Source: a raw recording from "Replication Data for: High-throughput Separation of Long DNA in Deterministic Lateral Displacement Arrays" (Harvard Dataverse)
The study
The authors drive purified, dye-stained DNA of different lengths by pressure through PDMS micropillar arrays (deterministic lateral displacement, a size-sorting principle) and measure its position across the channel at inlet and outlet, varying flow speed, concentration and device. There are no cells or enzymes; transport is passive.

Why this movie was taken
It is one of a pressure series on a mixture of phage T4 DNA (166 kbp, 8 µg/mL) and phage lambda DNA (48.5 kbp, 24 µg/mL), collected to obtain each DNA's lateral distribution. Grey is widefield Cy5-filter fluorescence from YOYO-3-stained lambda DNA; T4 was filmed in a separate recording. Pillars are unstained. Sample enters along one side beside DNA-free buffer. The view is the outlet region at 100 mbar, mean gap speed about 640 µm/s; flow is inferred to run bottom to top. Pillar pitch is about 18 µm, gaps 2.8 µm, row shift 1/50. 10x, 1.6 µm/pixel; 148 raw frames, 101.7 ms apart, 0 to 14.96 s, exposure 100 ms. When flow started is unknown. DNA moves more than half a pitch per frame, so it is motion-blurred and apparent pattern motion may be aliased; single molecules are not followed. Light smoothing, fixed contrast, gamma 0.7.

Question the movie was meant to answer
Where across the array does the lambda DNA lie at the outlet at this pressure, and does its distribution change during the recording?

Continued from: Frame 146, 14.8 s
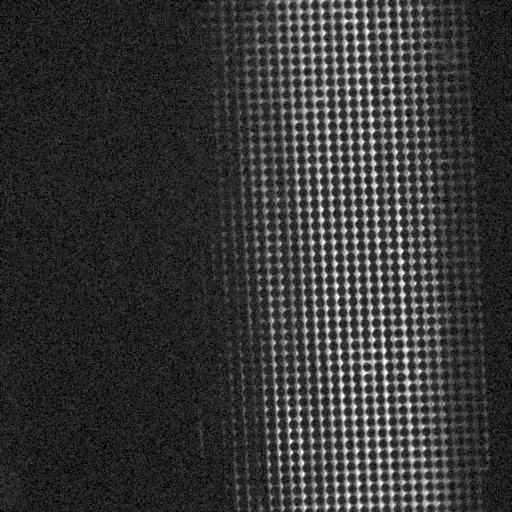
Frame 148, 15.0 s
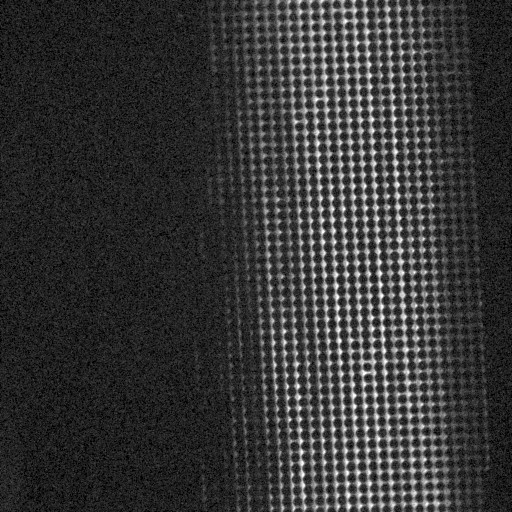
Over the last two frames the flow simply carries the lambda stream's existing pattern onward. The DNA-rich lane at the core's buffer-side edge lengthens downstream by about six rows, while at the upstream end several edge lanes are already dimming, so this widening also looks like a finite pulse. A faint packet in the outermost buffer-side lanes advances by a similar distance, roughly 600 µm/s.

The faint isolated DNA piece covers nearly seven rows at about 570 to 600 µm/s, and a second faint piece enters behind it in apparently the same lane. Two pieces this far out could share a bumped path, but both tracks are too short to test that.

The lambda band and the outlined pillar keep their places. The recording therefore ends with a steady mean position and fluctuations still arriving from upstream. Their origin, elastic or supply-driven, would need a view farther up the array or a more dilute sample to resolve.

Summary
Purified lambda DNA is carried passively through offset pillar rows, with no cells or enzymes involved. Shear in the gaps probably stretches its soft coils. From 0.0 s to 15.0 s, lambda occupied the same band, roughly 25 columns wide in an array about 30 columns wide: a dense core, a variable buffer-side shoulder and a steady sparse shoulder along the opposite array edge, probably the side wall.

Pulses kept arriving from upstream. The core widened toward the buffer at 2.2–4.2 s, narrowed slightly to 6.2 s, and widened again at 6.9–8.0 s. A centre-rich stretch followed at 8.4–10.6 s, then further widenings at 10.8–12.6 s and 14.4–15.0 s. Pulses moved at about 590 µm/s in the buffer-side shoulder but only about 450 µm/s in the core, and kept their lanes, so most formed before entering the view. Isolated pieces crossed the fringe at about 570–670 µm/s.

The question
The movie answers most of it. At the outlet, about 84% of lambda's signal above background lies in a core 15 columns wide and 9% in the buffer-side shoulder, with only some six columns beyond it nearly free of lambda. The band's centre varies by only about 0.1 column (standard deviation) without lasting drift. The core's buffer-side edge draws back by roughly one column between the first and last thirds, comparable with its fluctuations.

The distribution changes transiently: in mid-view, the core's buffer-side edge lies about two columns farther toward the buffer at 4.8 s than at 11.1 s. Total signal in a stretch of rows varies by about 5% while the buffer-side shoulder varies by about 16%, so uniformly stronger or weaker supply is not the main cause.

Fluctuations stay in their lanes over 40 rows, where zigzagging should have moved about 80% of the DNA one column. Lambda in this view therefore mostly behaves as if bumped, unless the flow itself follows the columns here. A companion recording at 200 mbar shows T4 peaking several columns nearer the buffer-side edge than lambda. This movie alone cannot show separation, the path from the inlet or the effect of pressure.

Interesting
1. Neighbouring lanes can change in opposite directions, and core-edge widenings recur roughly every 4 s, though 15 s is too short to call this periodic. Elastic flow farther up the array or uneven supply could cause it; known DNA waves in pillar arrays used much more concentrated lambda [PMC10603618]. Filming inlet and outlet together, while diluting the DNA at fixed pressure, would test this.

2. DNA patterns move more slowly in the core and toward the opposite wall than on the buffer side, and similarly at 200 mbar. Dissolved DNA may thicken the fluid, or the wall may slow it; tracer beads would tell.

3. Isolated pieces travel up to 12 columns outside the core, and two share a lane near the array's edge (6.3–7.8 s and 10.0–11.3 s), the brighter moving slower. They may be lambda joined through cohesive ends, tangles or leaked T4 signal. Bumping is well supported for their paths here; identities are guesses. Heating and quickly cooling the sample, imaging lambda alone, and short-exposure tracking would distinguish these.

4. A few core pillars stay brightly outlined, but the clearest outline, in the upstream half, vanishes at about 7.0–7.6 s as a DNA-rich stretch passes in the next lane, then returns. Permanently stuck DNA does not fit that well; an uneven gap leaking DNA between lanes, or loosely hooked DNA, fits better. Bright-field imaging and a buffer flush would test this.

